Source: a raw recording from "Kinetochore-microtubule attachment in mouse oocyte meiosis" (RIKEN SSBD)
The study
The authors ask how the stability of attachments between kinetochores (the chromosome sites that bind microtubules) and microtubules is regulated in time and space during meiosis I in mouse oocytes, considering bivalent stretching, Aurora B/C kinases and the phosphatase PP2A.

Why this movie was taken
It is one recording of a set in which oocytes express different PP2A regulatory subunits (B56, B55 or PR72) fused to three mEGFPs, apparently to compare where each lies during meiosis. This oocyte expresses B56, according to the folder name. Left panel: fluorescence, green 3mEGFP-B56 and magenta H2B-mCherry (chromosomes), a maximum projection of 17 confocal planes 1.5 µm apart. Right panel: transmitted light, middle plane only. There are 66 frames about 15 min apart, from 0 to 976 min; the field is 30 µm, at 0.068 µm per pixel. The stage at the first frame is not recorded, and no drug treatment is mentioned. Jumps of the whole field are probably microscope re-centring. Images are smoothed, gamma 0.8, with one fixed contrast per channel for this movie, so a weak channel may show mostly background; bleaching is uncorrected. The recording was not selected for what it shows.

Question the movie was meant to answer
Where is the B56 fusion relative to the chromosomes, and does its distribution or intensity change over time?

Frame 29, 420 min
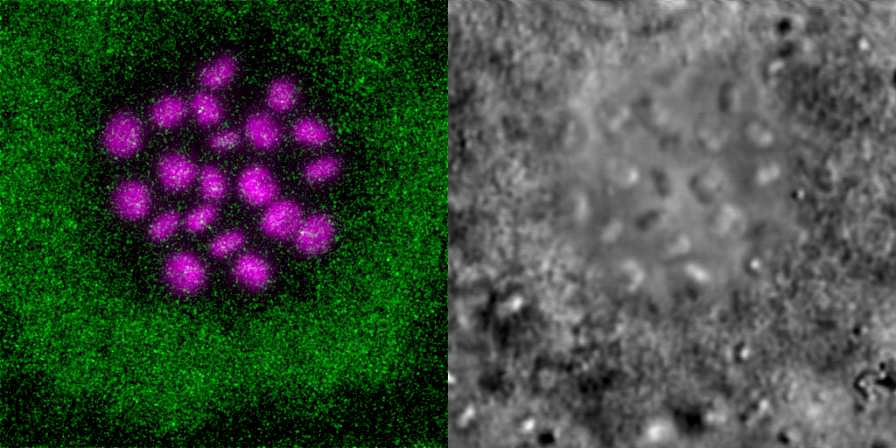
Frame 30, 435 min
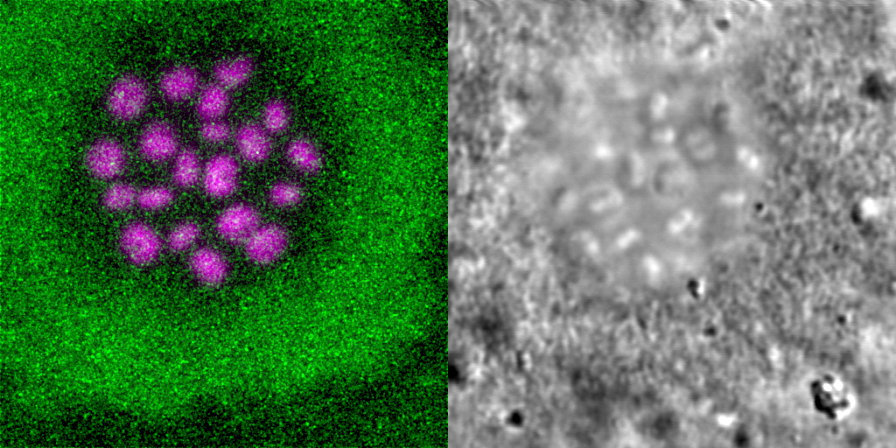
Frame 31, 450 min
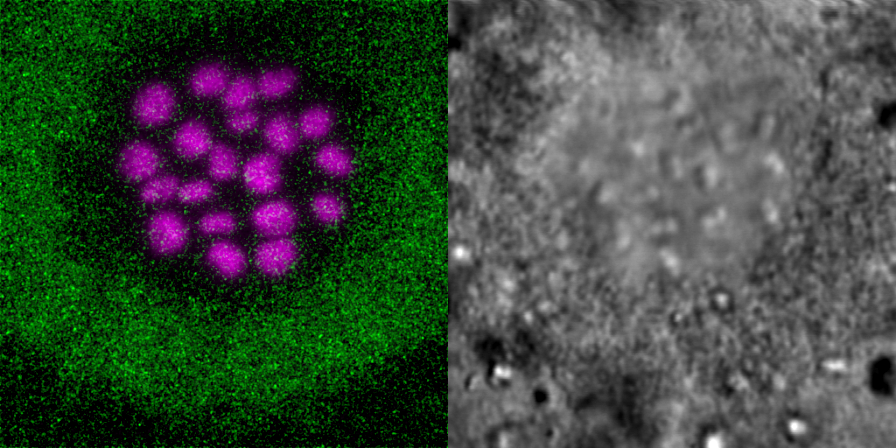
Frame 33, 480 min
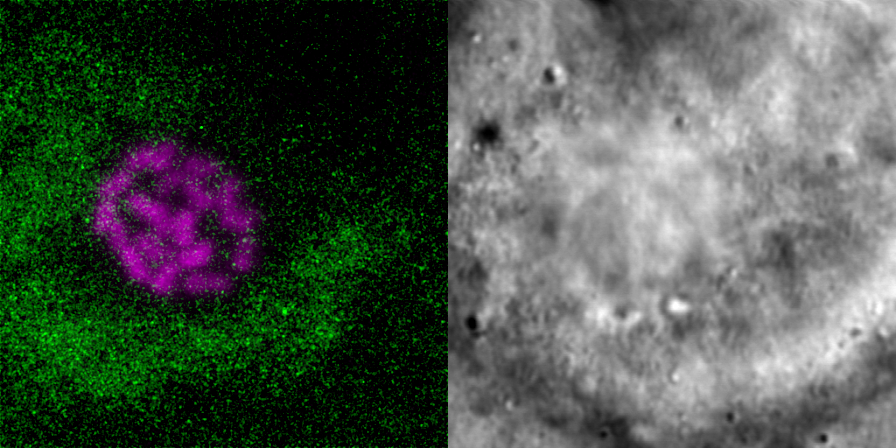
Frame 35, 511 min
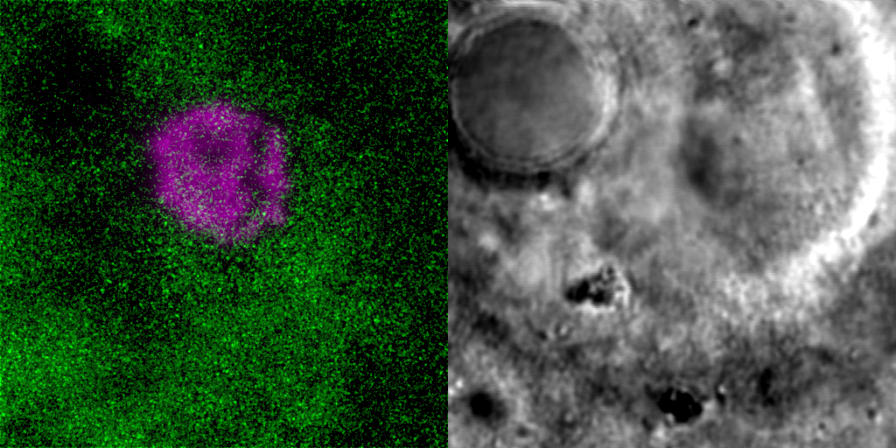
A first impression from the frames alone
3mEGFP-B56 gathers on chromosomes, disappears when the array is lost, and reappears on the second plate. Frames: the bivalents as a set carry a central B56 excess at 390-450 min. It is not detected from 465 to 571 min. A B56 band narrower than H2B-mCherry follows the plate from 841 min to the end. Known: BubR1-bound PP2A-B56 is reported to accumulate at kinetochores toward metaphase I [PMC7072534], and shugoshin-2 is reported to leave at meiosis I exit and return in metaphase II [PMC12436617]. Inference: one oocyte may load, release and reload PP2A-B56 across two divisions. Spindle orientation and depth changed at both transitions, and two other B56 oocytes showed no excess in meiosis I, so the cycle is provisional.

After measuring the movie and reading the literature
Phosphatase subunit leaves chromosomes between two egg divisions
In one of four mouse eggs the B56 part of the phosphatase PP2A was seen to gather on chromosomes before the first division, leave them for an hour or less, and return for the second; the movie under study shows the gathering and the return but became too dim to prove the loss.

Three events are claimed for the B56 subunit of PP2A in one oocyte: gathering on meiosis I chromosomes, loss as they separate, and return on the meiosis II plate. The key test, whether the loss exceeds the general dimming, fails in this movie. All green signal drops after 450 min and many pixels are clipped; a B56 excess that dimmed with the cytoplasm would be mostly undetectable.

The first event is real as an average. Bivalents do not exceed their surroundings until about 300 min, and by frames 28-31 the centre of each chromosome averages 1.8 times its background (36 views, 81% positive). Individual kinetochores cannot be scored. The spindle is end-on, so projection probably stacks paired kinetochores over each centre (inference). It does not create the signal, since one B55 and one PR72 oocyte lack it.

The return is real from 840 min: in 10 of 10 frames the plate is brighter than both flanks and the B56 band is narrower than H2B. Earlier brightness cannot be told from cytoplasm beside a dark region.

One sister oocyte, L23, shows the entire cycle side-on; that is 1 of 4 B56 oocytes. Dots at bivalent tips increase until anaphase. At 375 min 36 remain on the separating homologues; at 405, 420 and 435 min there are 1, 0 and 2; by 450 min there are 10. Local background and noise did not fall during this gap, so dimming is not the cause. B56 then strengthens for over eight hours at one end of each dyad and later spreads along arms. The return is seen in 3 of 4 oocytes (main, L23, L14). L15 shows no specific meiosis II signal on its scattered chromosomes, and L14 and L15 have very few meiosis I dots.

In 3 of 4 B56 oocytes a bright body appears between the separated sets, not in the main movie, B55 or PR72. Its position suggests central spindle and midbody.

What is seen is therefore a cycle in one oocyte, with parts in others. What is untested is its cause: the anchors (BubR1, shugoshin-2), transfer of the same molecules, and relevance to endogenous B56. The meiosis II pool differs in place and strength, so "reload" need not mean the same anchor.

Most of this is expected. The source abstract reports the meiosis I rise; shugoshin-2 is described as leaving at meiosis I exit and returning by metaphase II; B56 redirection to the central spindle is proposed in mitosis. The remaining novelty is the live timing of B56, from one oocyte with an overexpressed fusion, and the source figures were not available. Raw stacks with a centromere marker would decide the main movie.

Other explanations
(1) Main-movie loss is depth/clipping: not excluded there, about 40% as a substantial contributor; excluded as the cause in L23, where local green and noise did not fall. (2) H2B bleed-through: green ratio is below 1 at similar or brighter H2B at 120-180 min, and B55 and PR72 are negative. About 2%. (3) End-on spindle stacking kinetochores in the projection: probably makes the main movie's excess central and easier to see (about 40%); not the sole cause, since L23's rise is seen side-on (under 5%). (4) Late band is cytoplasm beside a dark vesicle: likely at 705-830 min, rejected from 840 min because both flanks are darker. (5) Crowding or merging hides puncta in L23's gap: merging should raise, not lower, the brightest-percent excess, and it fell. About 10%. (6) Overexpression causes the late spread over arms: L23's median/brightest ratio rises to 0.43 while H2B rises about 1.5-fold from 600 to 960 min; chromosome overlap contributes. About 40%. (7) The cycle is peculiar to L23, the oocyte with the strongest signal over its cytoplasm: cannot be excluded with 1 of 4; about 15%.

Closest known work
Nearest opened: PMC12436617 (opened). It states that Sgo2, needed for PP2A recruitment, is displaced at meiosis I exit and recruited again at high level toward metaphase II, citing Gryaznova 2021, Mengoli 2021 and others. Same cycle, for the anchor; in the passages read it is not shown live for B56. Left as new: the live timing of B56 itself (gap of an hour or less) in one oocyte, and a B56 body between the chromosome sets at that time.
PMC7072534 (opened): review; B56 and phosphorylated BubR1 accumulate at meiosis I kinetochores (Yoshida 2015). Same first rise only. PMC12357305 (opened): review; Sgo2 and PP2A-B56 at metaphase II centromeres, and KIF4A may redirect B56 to the central spindle in mitotic anaphase. Same steps separately. PMC8013787 (opened): Sgol2-PP2A deprotection; no live B56 cycle in passages read. PMC8967304 (opened): PP2A-A at kinetochores of fixed MII oocytes, falling with post-ovulatory age, and shugoshin overexpression spreading PP2A to arms; differs from the rising fusion in L23. PMC10979585 (abstract only): KIFC3 moves from centromere to midbody at telophase I; different protein. PMC6398977 (abstract only): mitotic B56 isoforms at centromere or kinetochore.

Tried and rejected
Shifted-mask z on whole masks is weak for the main movie, partly because shifted masks land on bright cytoplasm or dark vesicles. Puncta counting works in L23 but not in the main movie's meiosis I, so only averages hold there. Centroid profiles miss L23's tip signal and gave few isolated chromosomes in several windows; L14 and L15 gave no central excess with it (ratios 0.87-1.03). L15's spike at 405-420 min is the midzone array or mis-segmented midbody, not chromosome loading. The synthetic dimming of L23 frame 25 (22-26 puncta survive down to x0.25) did not keep the noise at its original level, so it is not used as proof; the observed ring and noise values are. A check returned nothing and was rerun as a check.

